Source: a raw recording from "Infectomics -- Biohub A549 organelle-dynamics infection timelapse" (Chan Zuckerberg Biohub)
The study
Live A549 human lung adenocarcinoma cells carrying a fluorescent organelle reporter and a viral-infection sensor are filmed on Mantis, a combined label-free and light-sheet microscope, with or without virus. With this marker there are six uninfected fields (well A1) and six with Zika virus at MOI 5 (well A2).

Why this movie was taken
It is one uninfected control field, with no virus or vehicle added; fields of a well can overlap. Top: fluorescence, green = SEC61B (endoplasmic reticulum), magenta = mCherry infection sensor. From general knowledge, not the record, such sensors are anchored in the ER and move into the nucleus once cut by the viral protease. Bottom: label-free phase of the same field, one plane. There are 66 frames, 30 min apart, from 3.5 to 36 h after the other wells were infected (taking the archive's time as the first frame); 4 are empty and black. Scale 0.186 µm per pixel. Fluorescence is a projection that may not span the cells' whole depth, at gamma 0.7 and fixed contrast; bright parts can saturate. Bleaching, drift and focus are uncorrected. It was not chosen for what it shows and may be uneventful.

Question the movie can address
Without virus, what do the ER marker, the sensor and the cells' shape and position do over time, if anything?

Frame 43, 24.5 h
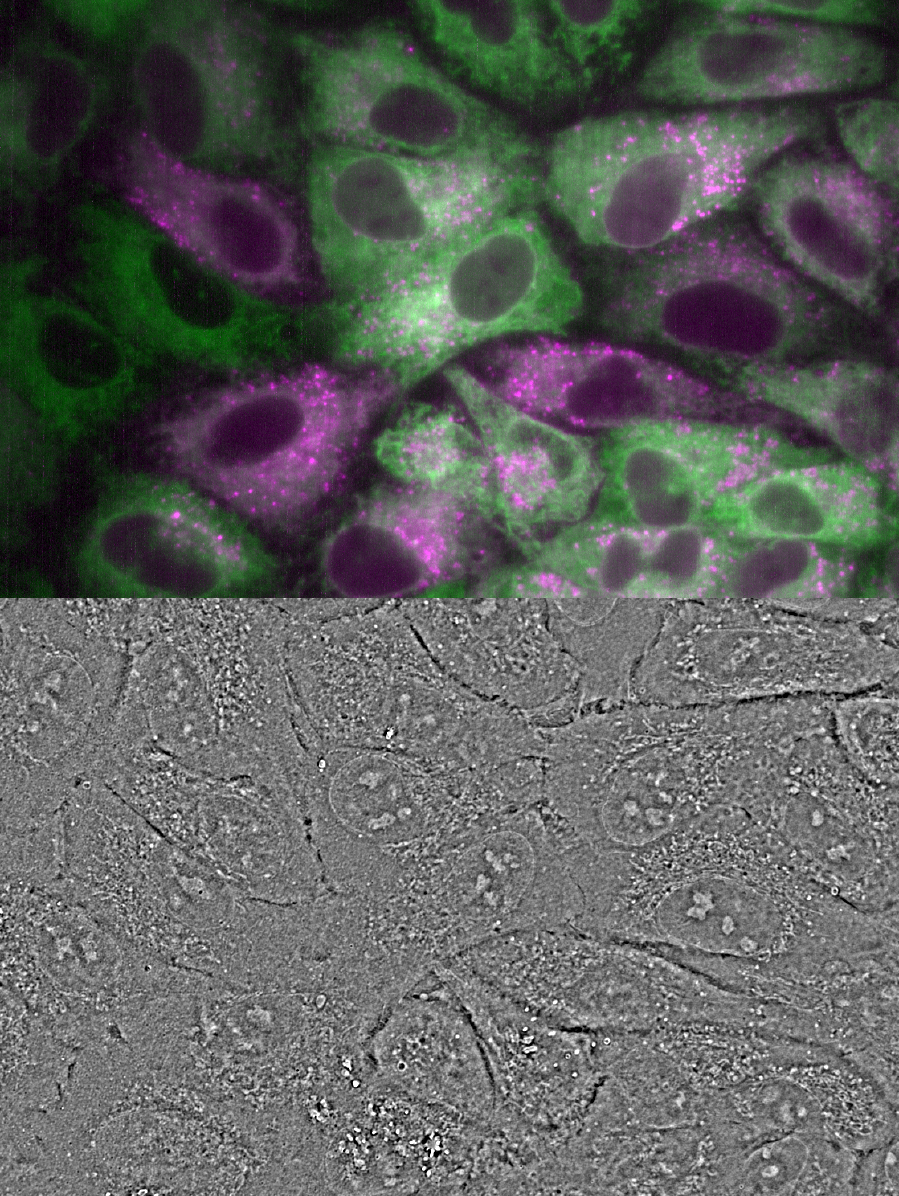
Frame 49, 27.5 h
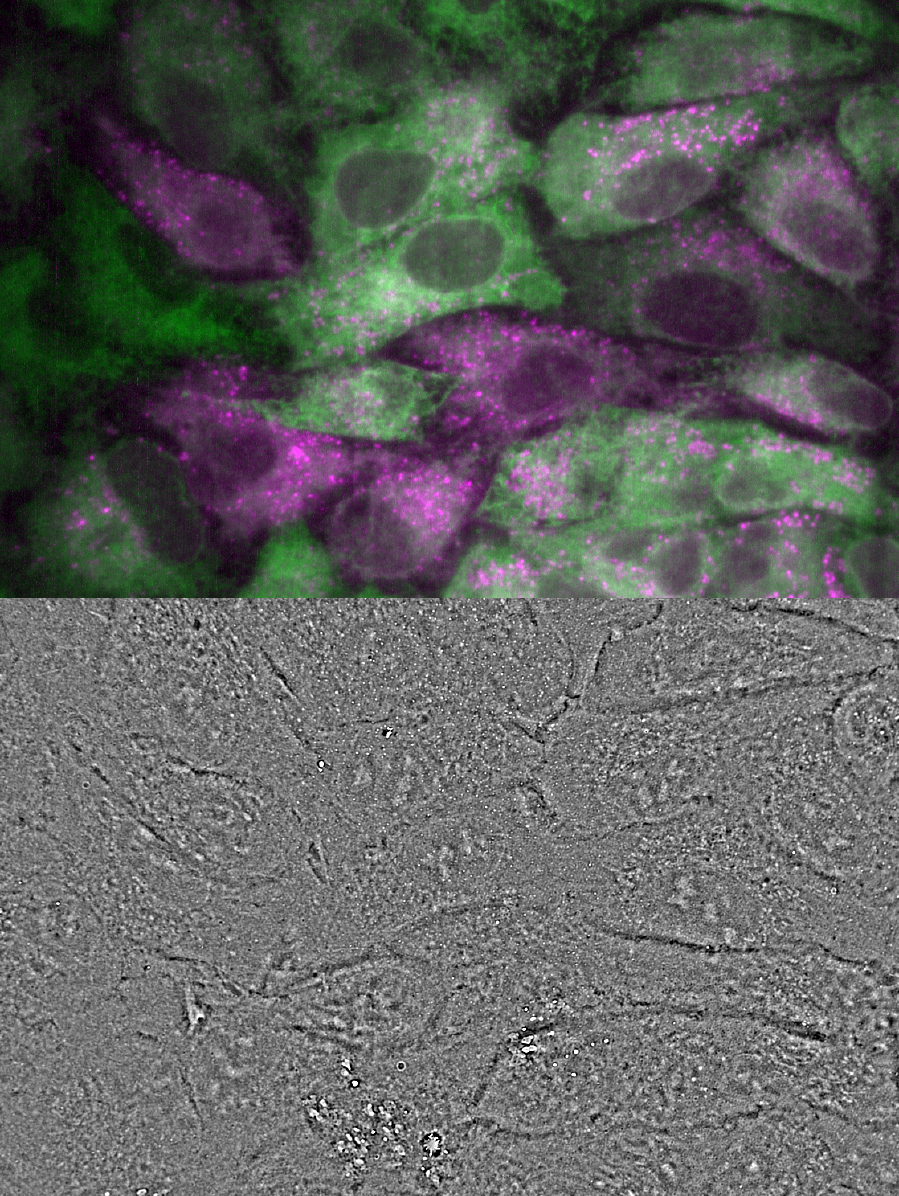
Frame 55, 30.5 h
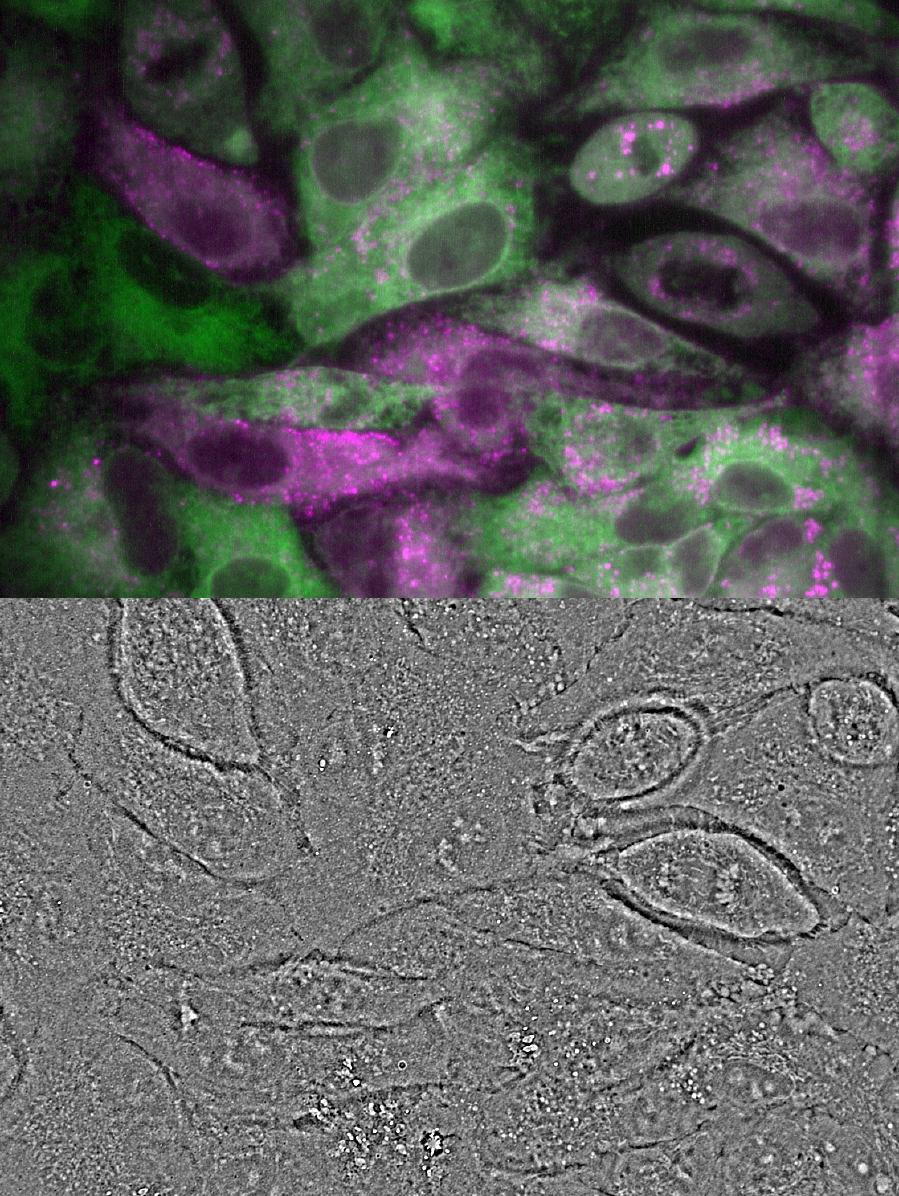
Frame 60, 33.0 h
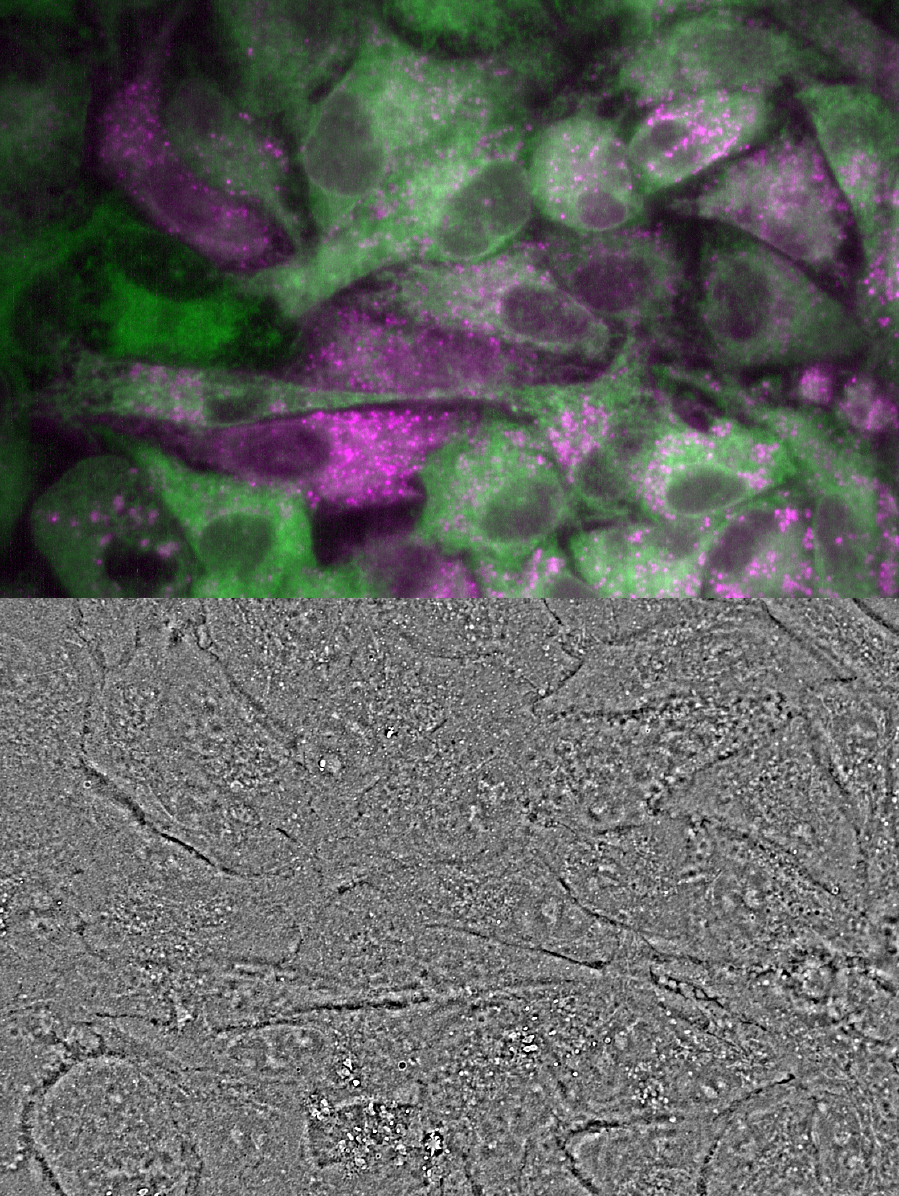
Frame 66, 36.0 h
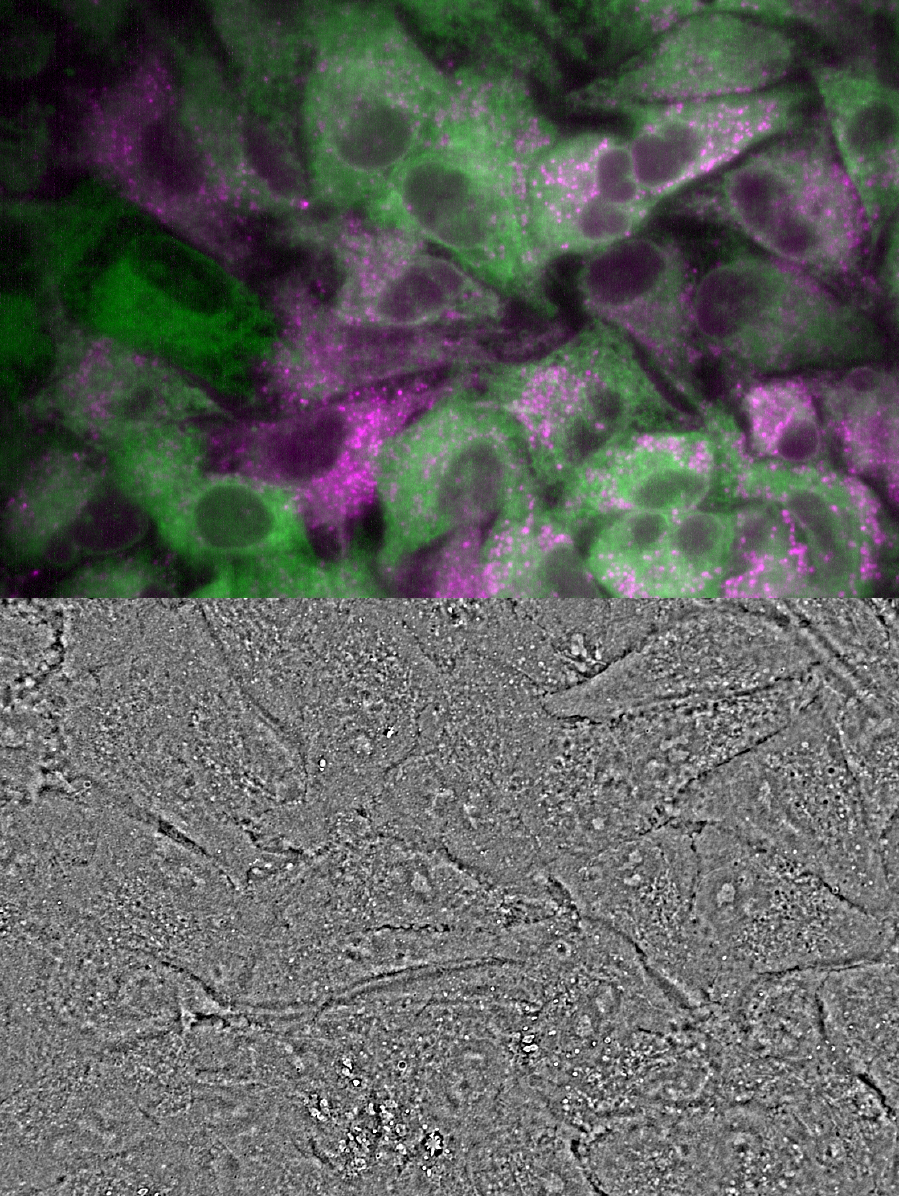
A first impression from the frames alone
Ring nucleus around the sensor cluster may mark chromosomes re-forming around a spindle pole. Seen: sensor puncta gather into a few very bright clusters at 30.5-31.0 h, one daughter's nucleus closes as a ring around its cluster by 32.0 h, and the other daughter has two rimmed compartments by 36 h. The notes treat this as a cluster caught in a fold. Established: endosomes and lysosomes commonly gather near centrosomes, and ring-shaped nuclei can form when chromosomes surround a pole. Inference: the cluster could sit on the centrosome, so the ring would record a spindle or centrosome-separation defect that also explains the abnormal sister.

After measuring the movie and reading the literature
Brief ring nucleus around a vesicle cluster
After one uninfected lung cancer cell divided, one daughter's nucleus looked for 30 to 60 minutes like a ring around a bright group of sensor-filled specks, then closed to a plain oval; a passing fold is the likeliest reading, but without depth, DNA or centrosome labels neither an overlap in the projection nor a spindle pole in the hole can be ruled out.

Stated first: whether the nucleus had a real hole, and whether a centrosome lay in it, could not be tested. There are no z-sections and no DNA, lamin or centrosome label, and the fluorescence is a projection that can lay vesicles over a nucleus. The ring is one daughter of one division.

When a cell leaves mitosis its lysosomes gather again around the microtubule-organising centre while the nuclear envelope closes (established; PMC8414588). Here the upper right-hand cell goes from intact nucleus (30.0 h) through a bipolar-looking plate (30.5 h) to two daughters (31.0 h), without sign of delay. At 32.0 h the right daughter's SEC61-negative nucleus surrounds a bright sensor spot in 0.96-1.00 of directions at every threshold; at 32.5 h this holds at three of four thresholds. The sister later shows two rimmed compartments.

The ring does not last. A cleft points at the spot, puncta then line up from it to the outside, and by 33.5 h the nucleus is a plain oval. At 32.0 h the largest cluster lies outside the nucleus on the side away from the sister (115-126 against 74-81, both clipped). That is where the cluster lies in 17 of 20 scorable daughters, by eye. I read this as a passing fold that caught some vesicles (about 50%, inference).

Several measurements go against this. At 31.0 h a single dominant cluster sits within about 9 px of the later hole, and at 31.5 h spot and outer cluster are nearly equal, so the enclosed spot may descend from the first cluster. Three of 20 daughters have the cluster on another side, and one pair has clusters facing each other at 31 minutes or less after division at this sampling. Dim spots inside other new nuclei reach enclosure 0.92, and ER signal at the spot is low; an overlay therefore stays at about 25%. A centrosome in the hole stays at about 15%: bipolar plate and prompt exit argue against a separation defect without excluding it. The sister's compartments may be joined out of plane.

No second bright ring was found in four other control fields of the same well; the infected movie was not scored. The nearest opened paper describes toroidal nuclei enclosing cytosol in many cell lines (PMC10822581); chromosomes bending round over-persistent poles are described in HeLa (PMC12669695). Only the reversibility in a live, unperturbed cell might be new, with n = 1.

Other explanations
1. Puncta above or below the nucleus, projected onto it (about 25%). For: the images are projections; ER signal at the spot is low; dim spots lie inside the outlines of other new nuclei with enclosure up to 0.92 (field_A_1_001000 f12) and 0.67-0.79 elsewhere, so the metric does not separate a hole from an overlay. Against: those spots are about 3.5 to 11 times weaker (7-21 against 74), and here an ER cleft points at the spot.
2. Chromosomes re-formed around a centrosome in the hole (about 15%). For: full enclosure; the dominant f56 cluster is near the later hole; bending around poles is known. Against: at f58 the largest cluster is outside on the pole side; the plate looks bipolar; division takes at most 1 h from intact nucleus to two cells, so no sign of delay.
3. Mis-segregation explaining both daughters (within the remaining 10%). Two sister compartments are seen, but its nucleus is one elongated body at f57-58 and one lobe is hidden at f59, so they may be joined out of plane.
4. Movie artefact: f54-61 are sharp and consecutive with steady mean intensity; the blurred frame is f45. Clipping affects brightness comparisons. Virus: uninfected well.

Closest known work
PMC10822581 (opened), nearest: toroidal nuclei, doughnut-shaped with a void holding cytosolic components, detected in 80% of screened cell lines and proposed as a marker of chromosomal instability. Same: ring around cytoplasmic content. Differs: scored in still images of nuclei; here the shape is outlined by SEC61 and lasts 0.5-1 h. Left as possibly new: reversibility in a live unperturbed cell, n = 1.
PMC12669695 (opened in part): in HeLa, loss of Aurora A activity in anaphase makes segregated chromosomes bend around NuMA-rich poles. Same: nucleus shaped around a pole at mitotic exit. Differs: perturbed, with DNA and lamin labels.
PMC8414588 (opened): lysosomes recluster around MTOCs in telophase; lysosomal dysfunction may give toroidal nuclei, citing Almacellas 2021 (PMC8032240, not in the open collection; not read).
PMC4350100 (opened): YB-1 knockdown gives lobulated nuclei at mitotic exit; no vesicle cluster.
The farnesylation-inhibitor donut-nucleus paper is remembered only; the search did not return it.

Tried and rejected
Phase-texture detection of mitoses was too noisy (about 90-110 candidates per movie where printed); divisions were picked by eye, so the census is not exhaustive. Field-overlap correlation was uninformative, so daughters from different fields are not assured to be independent wells or cells; all controls are one well. My first claim that the main cluster was always outside was dropped after a check. Enclosure as evidence for a hole was dropped after a check, as dim spots elsewhere also score high.

